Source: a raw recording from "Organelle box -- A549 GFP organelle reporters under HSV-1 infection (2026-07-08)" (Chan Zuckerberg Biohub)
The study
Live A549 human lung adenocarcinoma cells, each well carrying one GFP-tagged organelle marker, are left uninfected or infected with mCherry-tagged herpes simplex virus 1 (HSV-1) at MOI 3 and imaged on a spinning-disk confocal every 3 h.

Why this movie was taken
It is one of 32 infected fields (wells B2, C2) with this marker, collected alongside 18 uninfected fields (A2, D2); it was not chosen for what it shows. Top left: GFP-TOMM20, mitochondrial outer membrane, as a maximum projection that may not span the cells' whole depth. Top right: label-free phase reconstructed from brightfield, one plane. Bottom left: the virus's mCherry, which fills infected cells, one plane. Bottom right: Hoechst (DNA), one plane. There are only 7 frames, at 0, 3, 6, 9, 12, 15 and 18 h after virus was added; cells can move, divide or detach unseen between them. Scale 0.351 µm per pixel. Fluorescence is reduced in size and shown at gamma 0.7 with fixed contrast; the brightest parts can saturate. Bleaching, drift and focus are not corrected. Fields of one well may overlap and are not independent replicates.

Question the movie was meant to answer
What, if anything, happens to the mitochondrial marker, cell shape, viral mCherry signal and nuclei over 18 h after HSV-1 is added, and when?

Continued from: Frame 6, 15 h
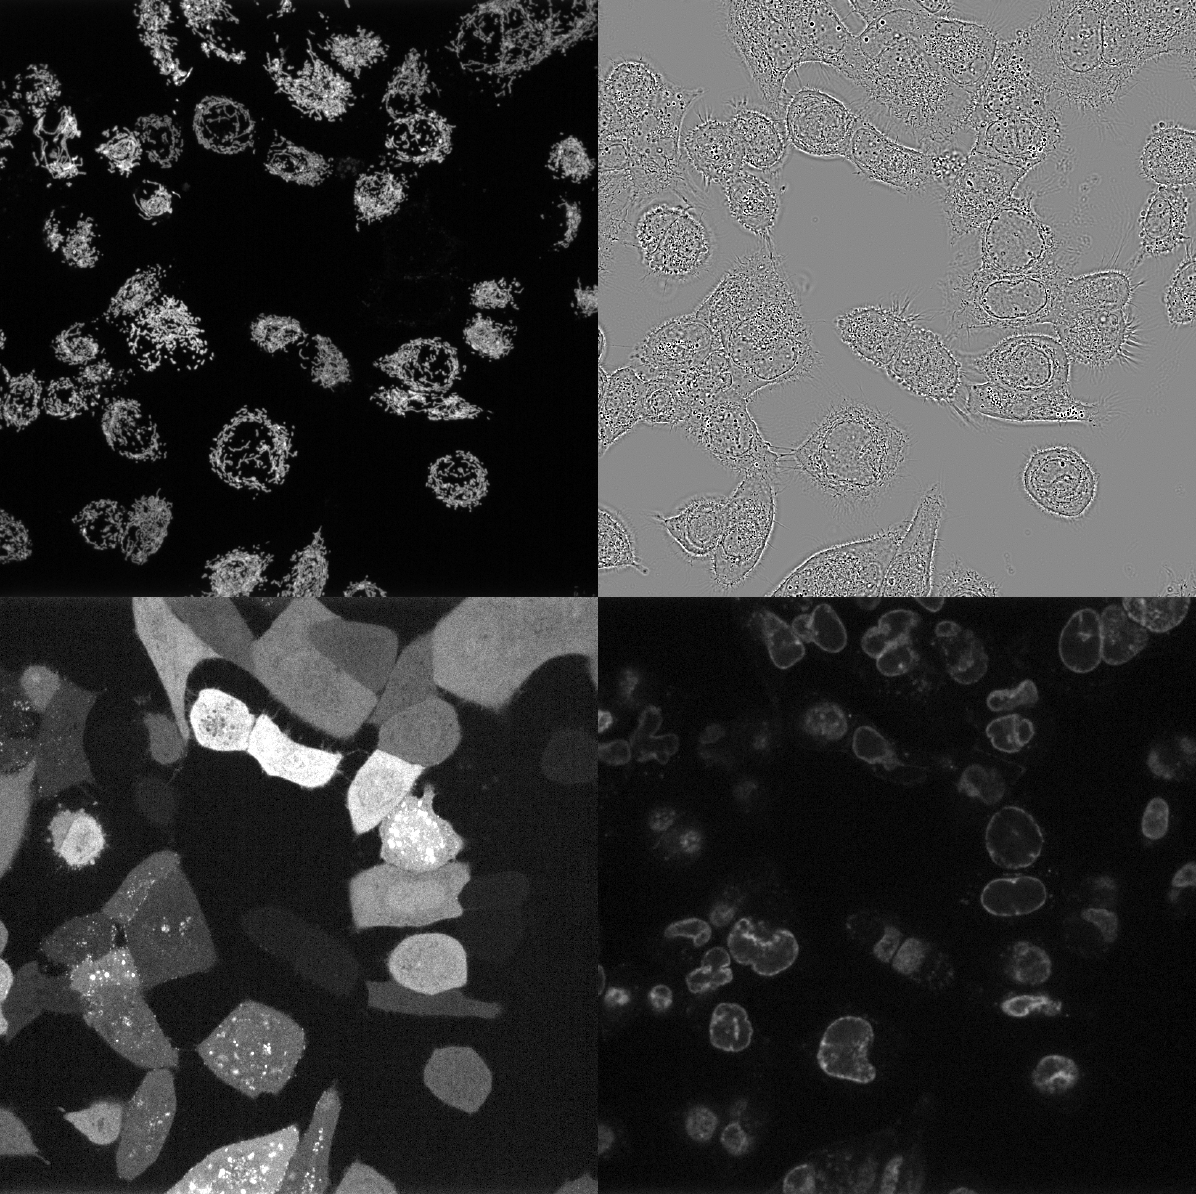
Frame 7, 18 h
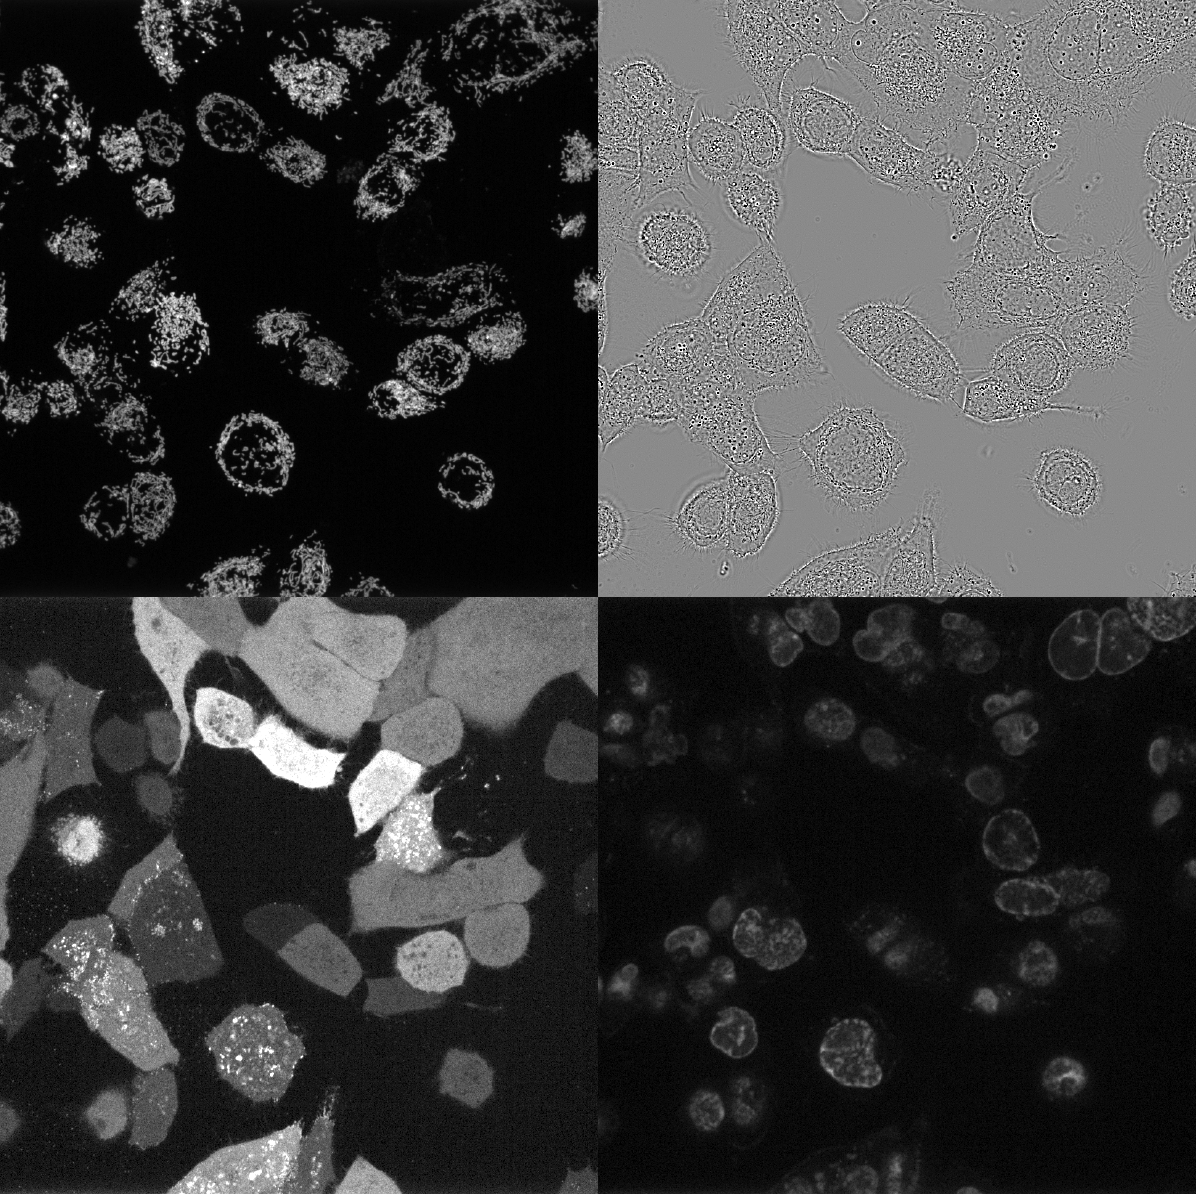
Infected cells now appear to be fusing. At 15 h the lower GFP-poor cell was about eight times brighter in mCherry than its dim right-hand neighbour; now mCherry runs evenly across both, at a level between the two. Two nuclei lie side by side, and GFP-labelled mitochondria have entered the formerly GFP-poor area. Together these favour cytoplasmic mixing over simple overlap. Two top cells have also equalised, with only part of a seam left, and a punctate pair left of the gap has lost its boundary, so they may be fusing too. In other work, mutations in four HSV-1 genes can make neighbouring cells fuse (PMC5962101); whether this virus carries one is unknown. mCherry can therefore spread without a cell expressing it itself.

Mitochondria are now mostly short pieces or grains, including in the far-left cells that had thick filaments, suggesting more fission or less fusion. Rings remain around some nuclei, but there is no uniform collapse.

Some nuclei that were hollow at 15 h now show beaded DNA within the rim; chromatin may have changed, or the plane may cut nearer the nuclear surface.

The upper GFP-poor cell has retracted further, leaving mCherry-bearing remnants behind. mCherry-free spaces, probably vacuoles, multiply in a bright cell just below the fused pair. Most cells remain attached; the far-left pair is still rounded and unequal in mCherry.

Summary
HSV-1 delivers its DNA to the nucleus, expresses and copies its genes there, and progressively takes over the host cell. In these A549 cells, viral mCherry was undetectable at 0 and 3 h. It appeared in a minority of cells at 6 h and in about twenty-five by 9 h, and had reached almost the whole sheet by 15 h. The uneven timing probably reflects differences in viral dose and speed of expression, although local spread is possible. Many cells pulled in their edges by 6 h, before most showed mCherry; some respread and most stayed attached. From 9 h, host DNA moved into rims and strands, and many nuclei looked hollow by 15 h, probably because viral replication compartments filled them. Mitochondria varied from the start, lengthened overall by 6–9 h, then shortened from 12 h to mostly short pieces or grains at 18 h, without uniform collapse around the nucleus. At 18 h, at least one pair of cells appeared to have fused.

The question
The movie answers this well for mCherry and nuclei and partly for the rest. The viral signal is absent at 0–3 h, first seen at 6 h, then brighter and more widespread through 15–18 h; three uninfected fields show none. Chromatin margination is clear in many nuclei, from 9 h and more widely at 15 h, although the single plane changes how hollow a nucleus looks. Uninfected nuclei stay evenly filled, and some cells divide. Cell retraction starts by 6 h, in positive and negative cells alike: cell cover falls from about 78% to 66% over 18 h here and falls in two other infected fields, while uninfected sheets close to about 98–100%. Infection or its inoculum is therefore the likely cause. Mitochondria lengthen early and shorten from 12 h in all three infected fields. The early lengthening is weaker or absent without virus, but uninfected networks also drift shorter as GFP dims, and their 18 h values overlap with the infected ones, so late fragmentation is less securely viral. It does not follow mCherry level consistently.

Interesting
1. The lower GFP-poor cell and its right-hand neighbour probably fused between 15 and 18 h: mCherry evened out, two nuclei share the area, and GFP-labelled mitochondria entered it. I am fairly confident. Two other pairs evened out in mCherry over the same interval and may be fusing. Imaging every few minutes with membrane dye, and a glycoprotein B-deficient virus complemented for entry, would test it.

2. mCherry puncta in the upper GFP-poor cell lay within the nuclear outline at 6 h and mostly so at 9 h, then also spread through the cytoplasm from 12 h. This order suggests a viral assembly or aggregate that forms in the nucleus; in other work some tagged capsid proteins aggregate there (PMC3432071), but the tag here is unknown. Lysosomes or taken-up debris could still explain cytoplasmic puncta. Capsid and LAMP1 staining, with z-stacks, would distinguish these.

3. Chromatin margination seems only loosely tied to reporter brightness: at 9 h the lower GFP-poor cell already had a DNA rim with faint mCherry. Genome replication may start before much reporter accumulates, but a thin, spread cell could also look dim. I am moderately confident. ICP8 staining or EdC labelling, alongside whole-cell mCherry measurement, would test it, as would blocking viral DNA synthesis.

